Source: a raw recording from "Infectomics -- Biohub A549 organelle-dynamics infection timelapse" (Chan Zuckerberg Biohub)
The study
Live A549 human lung adenocarcinoma cells carrying fluorescent reporters were imaged in 3D over time on the Mantis label-free and light-sheet microscope under three conditions: uninfected, dengue virus (MOI 5) and Zika virus (MOI 5), each filmed in 81 fields of one well.

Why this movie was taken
It is one of many fields collected for an organelle-dynamics resource, not chosen for what it shows. This one is an uninfected control from well B2, with no virus or vehicle added. Left: fluorescence, green = CAAX-mScarlet (plasma membrane), magenta = H2B-IFP (nucleus). Right: label-free phase of the same field, one plane. 0.260 µm per pixel; 11 frames, 120 min apart, from 5 to 25 h after the other wells were infected (taking the archive's hours post perturbation as the first frame). Fluorescence is a projection that may not span the whole cell depth, reduced in size, shown at gamma 0.7 with fixed contrast; the brightest parts can saturate. Bleaching, drift and focus are uncorrected. No channel reports infection. Fields of one well can overlap, so they are not independent replicates.

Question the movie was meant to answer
How do the membrane, nuclei and phase appearance of uninfected cells behave over these 20 h, as a reference for the infected wells?

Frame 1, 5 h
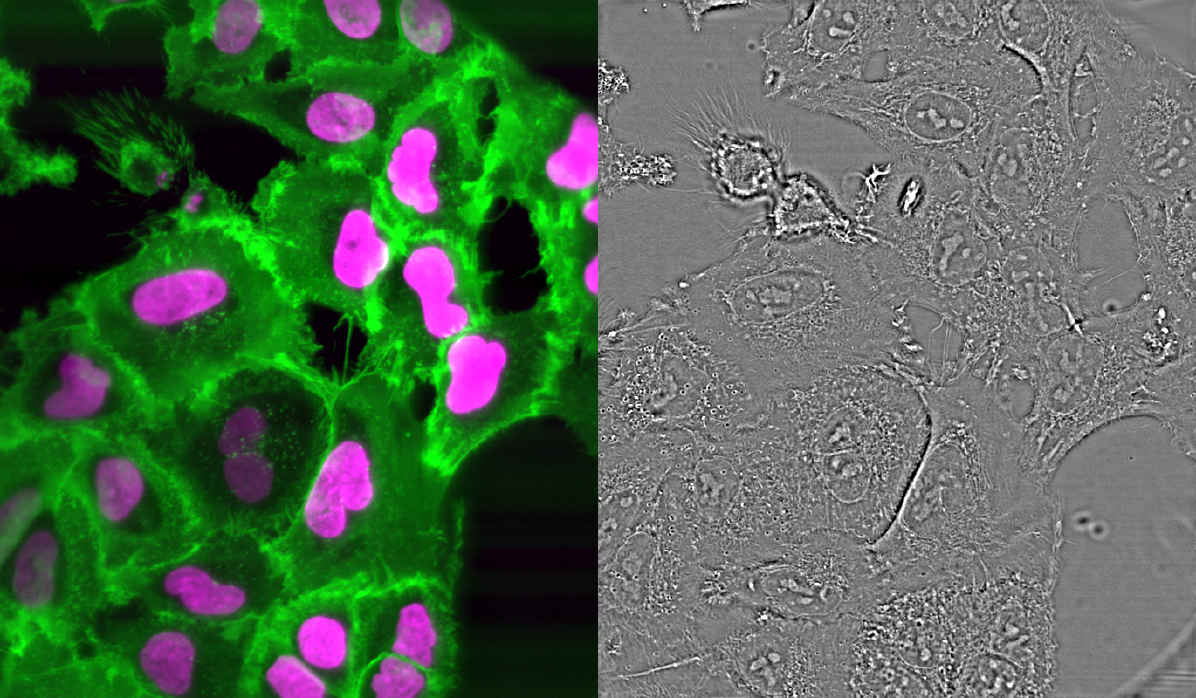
These are A549 cells, a lung adenocarcinoma line that spreads as a flat epithelial sheet, adhering to neighbours and extending protrusions wherever there is open substrate. CAAX-mScarlet is a lipid-anchored reporter that lines the inner face of the plasma membrane and also marks some internal membranes; H2B-IFP is built into chromatin. Phase adds nucleoli, granules and vesicles. With no virus here, the movie probes how much growth, movement and death occur anyway, the baseline for the dengue and Zika wells.

At 5 h the sheet is mostly well spread but incomplete. CAAX is strongest at contacts and in ruffled, spiky edges bordering the gaps, where membrane is folded or stacked, and thin processes bridge one small gap. A smooth concave free edge suggests a margin under tension. Most nuclei are in interphase, with clear nucleoli, and no metaphase plate is visible. Several are lobed, and one large cell holds two nuclei, probably from failed cytokinesis; its CAAX puncta, most of them close to the nuclei, are probably endosomes. H2B brightness varies widely, more likely from reporter expression than DNA content alone, though the brightest nuclei saturate.

Two compact, rough bodies in the upper gap are probably daughters just finishing division: they are similar in size, meet at a narrow neck, each hold one small compact scrap of H2B, and one keeps a fringe of long fibres, as a rounded mitotic cell does where it still grips the substrate. Most of their chromatin would then lie outside the projection. Dying, retracted cells cannot be excluded from one frame.

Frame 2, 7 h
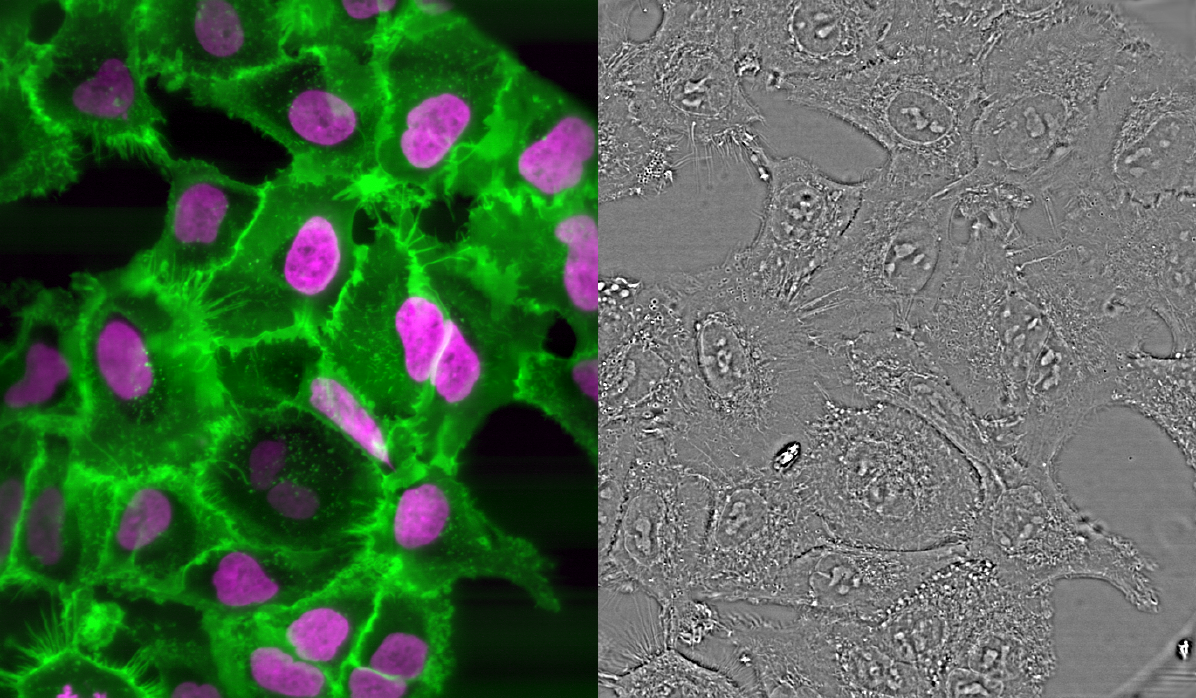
The sheet is closing its gaps by crawling and spreading. CAAX-marked cells now cover the small central hole and most of the larger one to its right, with spikes and ruffled edges at the new contacts. The lower right cell pushes a blunt process into open substrate, probably by actin-driven protrusion, while a concave, probably tensed edge persists beside it.

The rough pair has given way to well-spread cells with intact, fairly small nuclei, which supports daughters finishing division rather than death. One nucleus sits on the site and another flanks it, but the first carries nearly twice the H2B signal, so which cell is the second daughter is uncertain at two-hour spacing.

Neighbours are also crowding: two nuclei lie pressed together across a bright CAAX seam, and another is squeezed long beside the binucleate cell, which keeps both nuclei and its puncta. The squeezed nucleus narrows to a fine H2B point aimed at the rounder nucleus below it. These two lie where one large bilobed nucleus lay at 5 h, so that may have been two overlapping sister nuclei, still attached. At the lower left, a cell fringed with fibres and holding irregular H2B clumps may be in mitosis, though it is cut off. H2B dims overall by about a quarter; other control fields dim too, so this is probably bleaching or acquisition rather than chromatin change.

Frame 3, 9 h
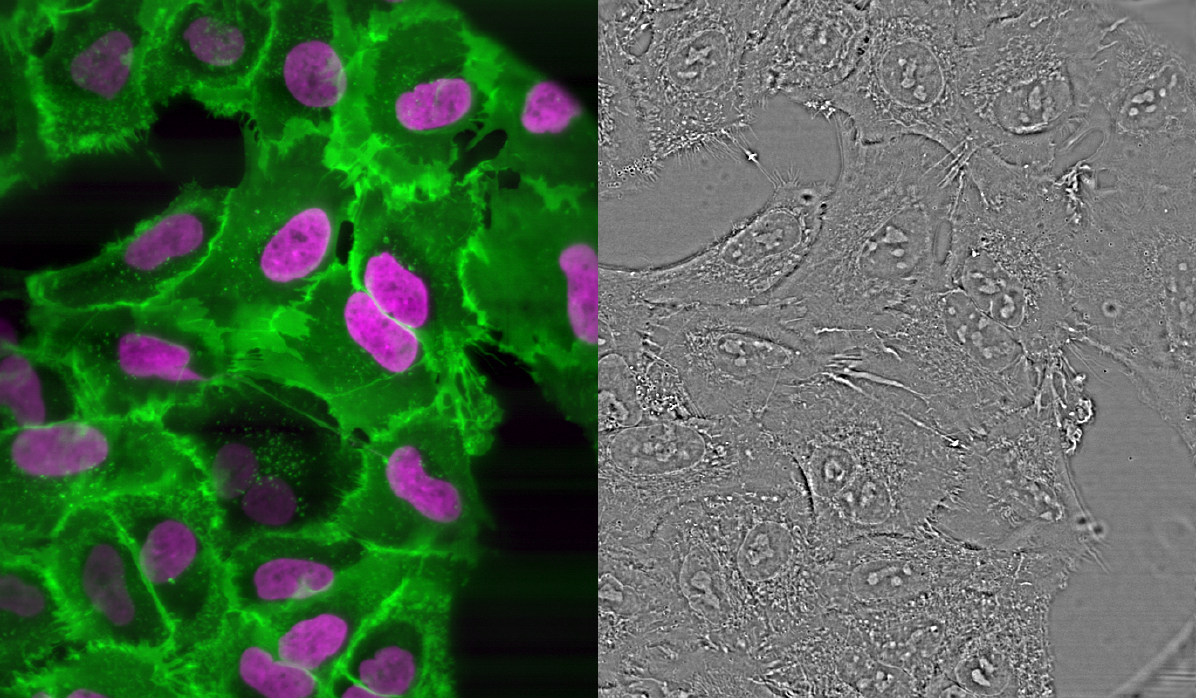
Two cells crawling apart are drawing out what is probably a chromatin bridge between their nuclei. From the tapered nucleus now farther left, a thin H2B thread, coated by a CAAX strand and carrying one small bright bead, runs most of the way to the kidney-shaped nucleus near the right margin. The nuclear centres are about 77 µm apart. The tapered nucleus is probably the one squeezed beside the binucleate cell, which has left that place; it pointed at its neighbour already when the two were about 32 µm apart. Faulty chromosome segregation in a division that was not seen is the likeliest origin.

Closure of the sheet is not one-way. At the right margin the blunt process has withdrawn, and the open area has grown as the cells across it pulled back. A frayed CAAX-rich edge and a thin tether in phase remain, probably retraction fibres still adhering to the substrate. At the left gap, by contrast, one cell has stretched a long tapered process along the free edge. The tightly apposed nuclei have pivoted and shifted together, still separated by a CAAX seam, so they belong to two adhering cells.

The binucleate cell's puncta still lie close to its nuclei, mostly on one side. The suspected mitotic cell at the lower left is no longer recognisable; its outcome is out of view.

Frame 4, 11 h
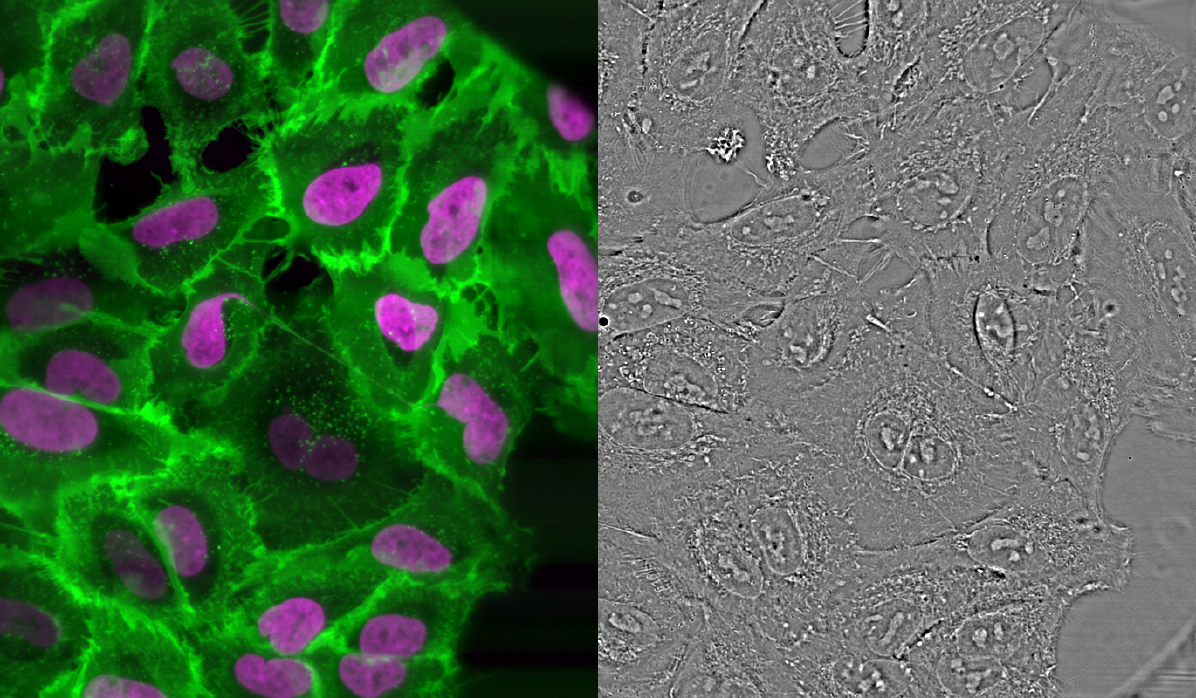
The two suspected sister cells are now clearly joined nucleus to nucleus. A taut H2B thread runs almost without a break from a thick curved tail on the tapered nucleus to the kidney-shaped nucleus near the right margin, still with its bead and still coated by CAAX. This is probably a chromatin bridge left by faulty chromosome segregation, wrapped in membrane and pulled straight as the cells hold about 73 µm apart. The tail suggests that the thread is drawing the nucleus out at its base. The division was not seen.

The closely apposed pair have separated, confirming that they were independent cells. One nucleus has moved up; the other, probably the lower one, is compact, folded and brighter for H2B. Compression or early mitotic condensation could explain this.

Where overlapping cells pulled apart, a new central gap has opened, crossed by thin fibres, while a bridging process now divides the left gap. Cells have partly refilled the right gap, so closure keeps reversing locally. The binucleate cell has spread into space beside it, its nuclei still paired and puncta still perinuclear.

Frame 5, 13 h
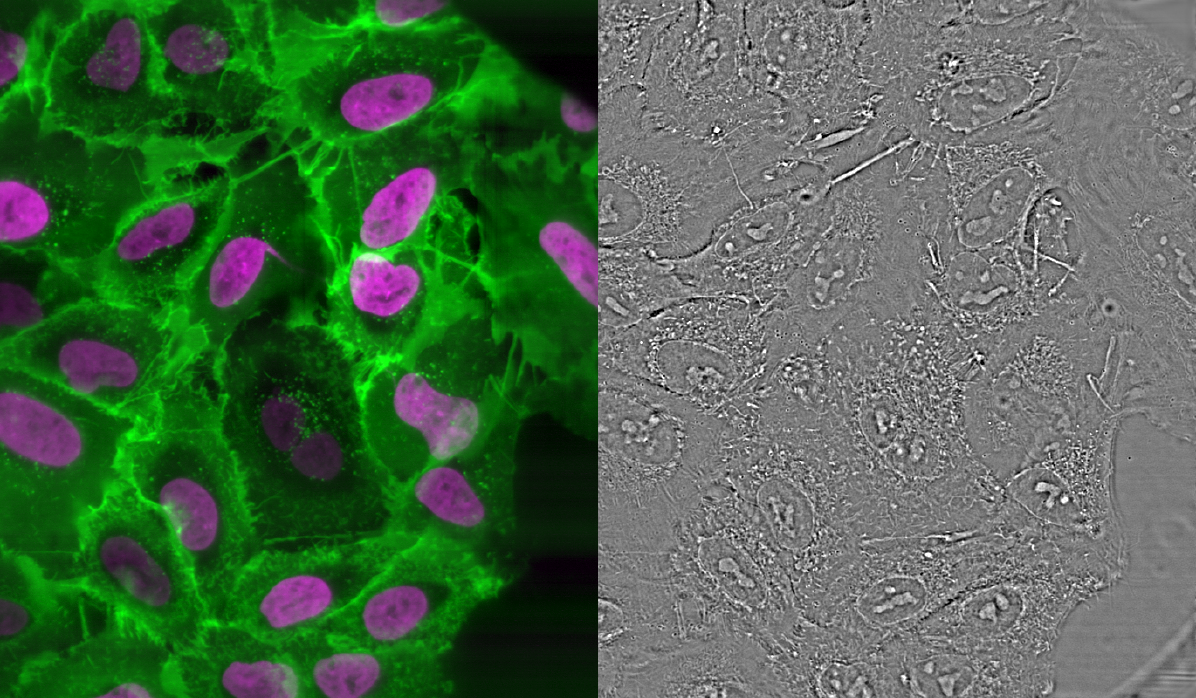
The suspected sisters are still probably linked by chromatin, although they have moved closer, to about 64 µm between nuclear centres. A long, slack H2B thread curves away from the tailed nucleus and disappears beside the compact, folded one, while a shorter strand ending in the bead leaves the formerly kidney-shaped nucleus and points back toward it. No H2B is detected across the roughly 13 µm between them, and the long CAAX strand is gone. The middle could have snapped, but it also passes by the thick edge of the folded cell and may simply lie out of plane. Both cells stay spread with intact nuclei.

The compact, folded nucleus did not enter mitosis: it keeps its outline and nucleoli, which favours compression, now against the nucleus just above it.

The tailed cell has spread into the central gap, and neighbours have covered most of the left one, leaving fibre-crossed slits and a taut CAAX tether. To the right of the compact cell, a mesh of straight threads borders a new small opening, probably retraction fibres left by cells pulling apart. The binucleate cell's puncta stay about as close to its nuclei as before, consistent with a stable perinuclear endosome pool.

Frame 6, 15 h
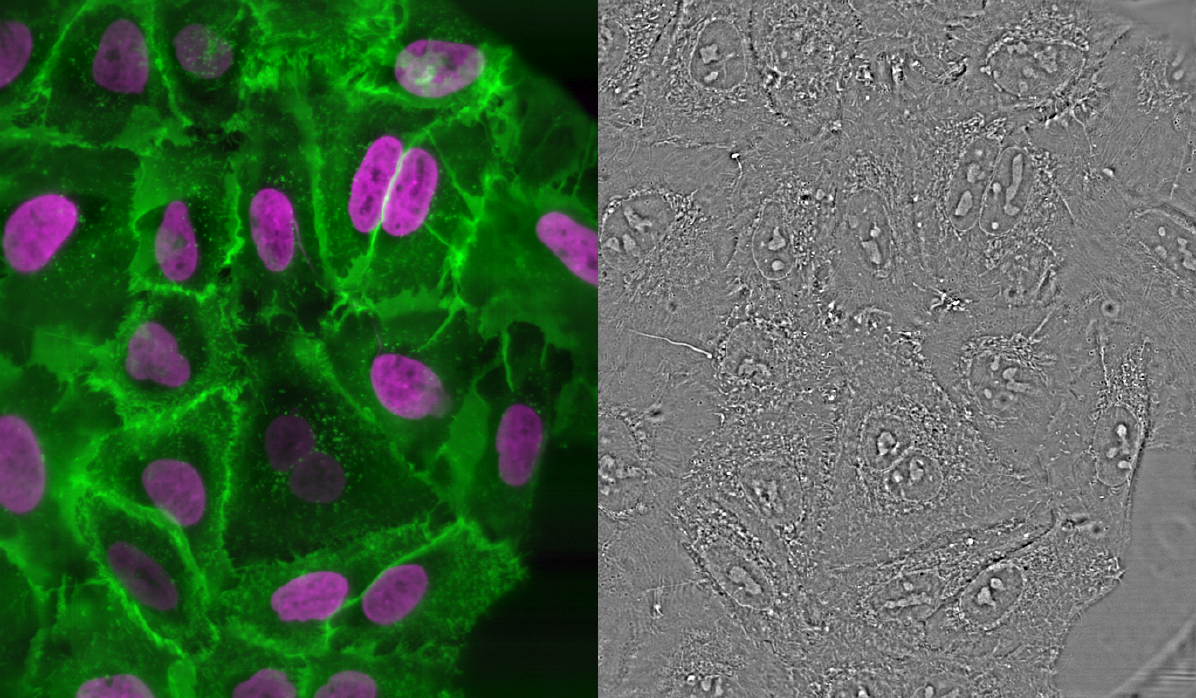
The chromatin bridge can be followed again between the suspected sisters as they come closer, to about 54 µm between nuclear centres. A thin H2B thread leaves the tailed nucleus, passes its bright bead and reaches the formerly kidney-shaped nucleus, crossing the CAAX-rich contact between the cells with only short faint stretches. This strengthens the idea that these are sisters from faulty segregation and that the bridge did not break while its middle was out of sight. Both nuclei are otherwise smooth with clear nucleoli.

The compact, folded nucleus has opened into a smooth oval beside its neighbour, separated by a straight CAAX seam. That rapid recovery fits reversible squeezing as the cells slid from end-to-end to side-by-side.

Neighbours have spread over most of the left and central gaps, while a cell has elongated along the right free edge. The binucleate cell's puncta now lie on both sides of its nuclei, at much the same distance from them, so the pool is redistributing around the nuclei rather than moving steadily inward or outward.

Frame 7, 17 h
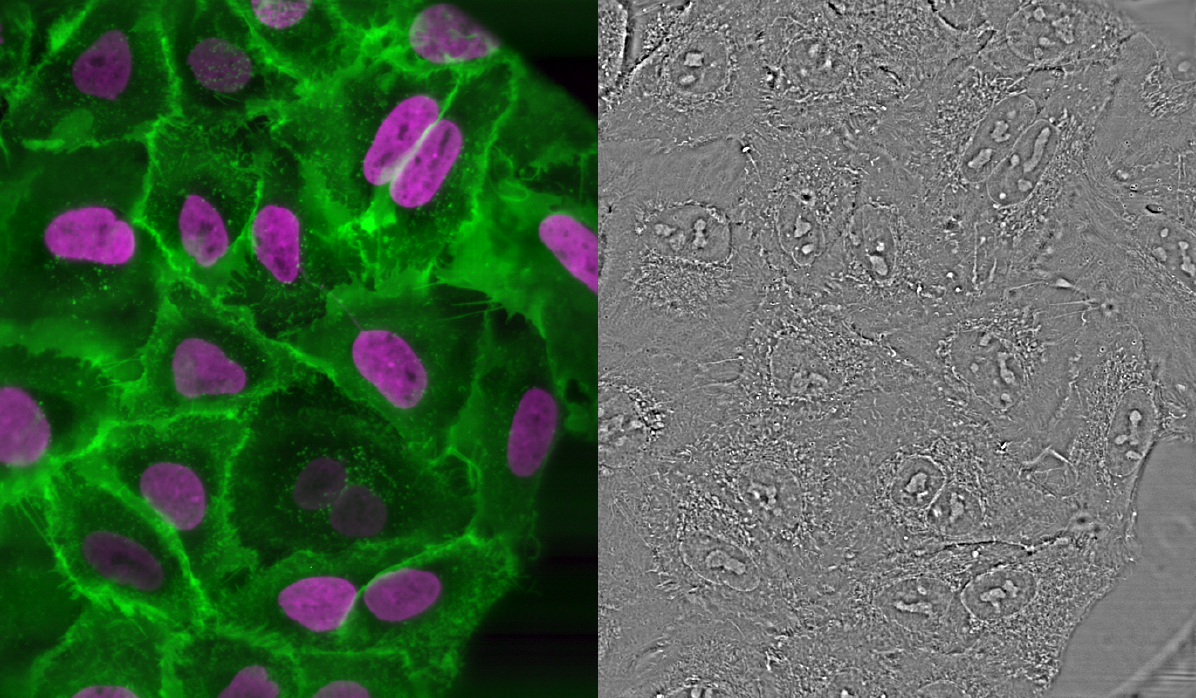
The two suspected sisters are still joined by chromatin. A thin, straight H2B thread, still carrying its bead, runs almost without a break from the lower edge of the tailed nucleus to a small point on the other nucleus, and the two nuclear centres lie closer together than at 15 h, at about 43 µm. The point where it meets the second nucleus suggests the thread pulls on the envelope, yet both nuclei keep their nucleoli.

Around them the sheet is knitting together. Neighbours have covered most of the remaining slits, and CAAX now outlines more continuous contacts, including around the binucleate cell. Nuclei deform as cells shift: the lobed one has smoothed into a triangle, while one at the left has gained a cleft beside a contact, probably from local compression. No cell is visibly dividing or dying.

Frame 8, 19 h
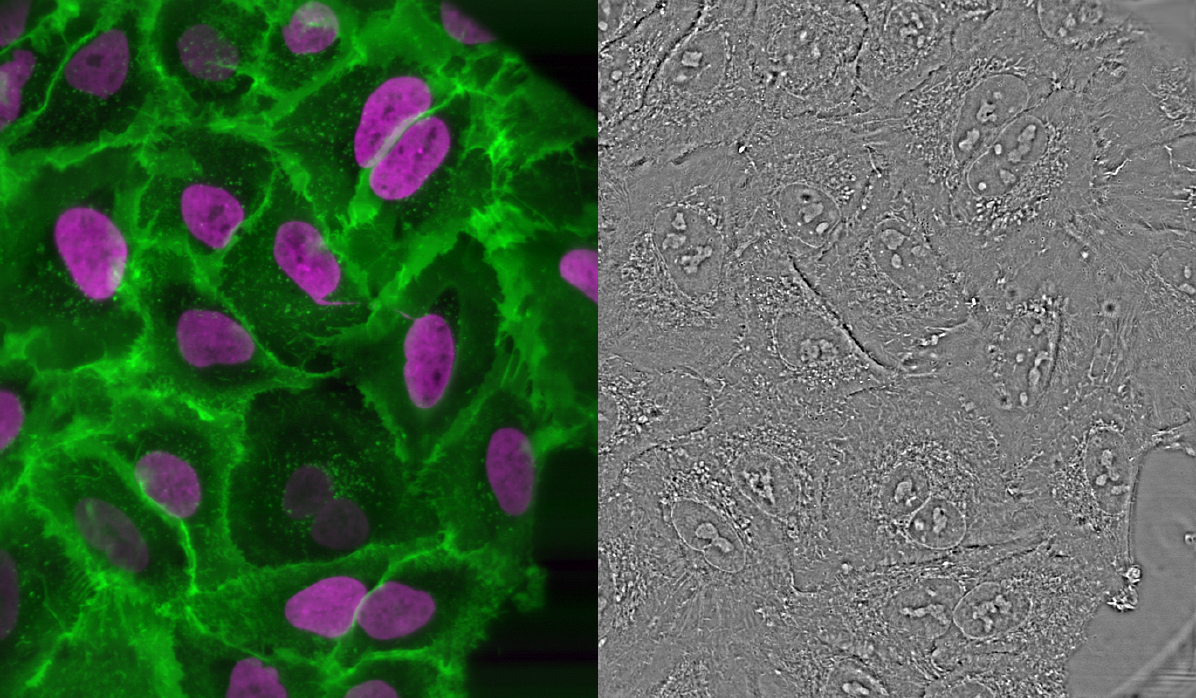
The suspected sisters remain linked by chromatin. A thick, tapering H2B tail now extends from each nucleus, and the bead sits between the tips at the CAAX-rich contact, with only a few micrometres of faint thread left between. The tapering probably marks where the bridge draws each nucleus out at its base. Chromatin recoiling after a break could look similar, but the bead is still in line between the tails. The nuclei are about as far apart as before, near 40 µm, so nothing suggests a sudden release. Both stay intact with clear nucleoli, though the lower one has rotated upright and is slightly indented.

Elsewhere, nuclei keep turning as neighbours shift. The cleft nucleus at the left has turned upright and become a smooth oval, supporting reversible compression. The sheet is still under tension: a straight, dense edge and small slit have formed beside the triangular-nucleus cell, and cells at the upper right show a fan of fibres, probably from retraction. The binucleate cell's puncta remain grouped around its nuclei. No division or death is evident.

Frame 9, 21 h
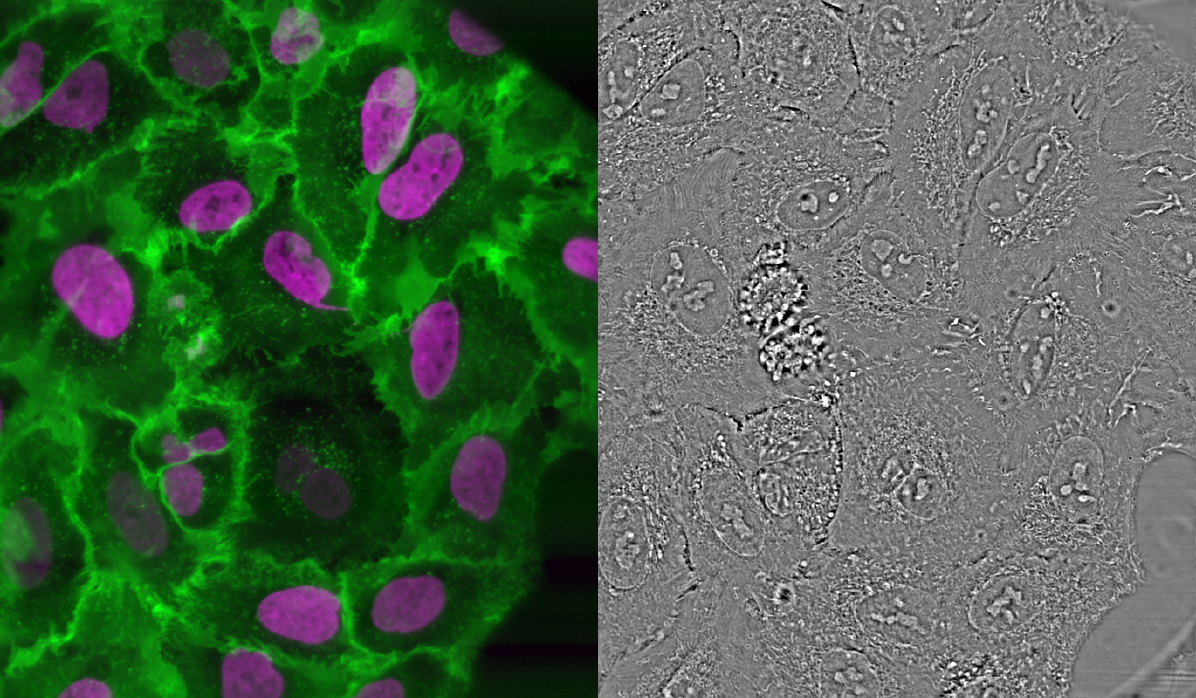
Two cells have probably divided in this interval, the clearest proliferation so far. The triangular-nucleus cell is gone, along with its taut edge. In its place sit two abutting, similar-sized, rough bodies, each with ruffled CAAX and only a scrap of H2B. They resemble the pair at 5 h, which gave way to spread cells, so rounded daughters with chromatin largely outside the projection are my best guess, though a dying, fragmenting cell is not excluded.

Just below, one nucleus beside the dim-nucleus cell has become two smaller groups of chromatin across a new CAAX seam, as expected after cytokinesis. The upper and lower groups carry similar amounts of H2B and together match the single nucleus at 19 h, which points to an even division. The lower nucleus is smooth; the upper is split into lobes, more likely a nucleus still reassembling than badly segregated chromosomes.

The tailed nucleus keeps its H2B tail, and a fainter thread from its suspected sister curves back through the bead toward it, so the chromatin bridge has probably survived another interval with the nuclei about 40 µm apart. The closely apposed nuclei at the upper right have slid along each other. The binucleate cell has not divided.

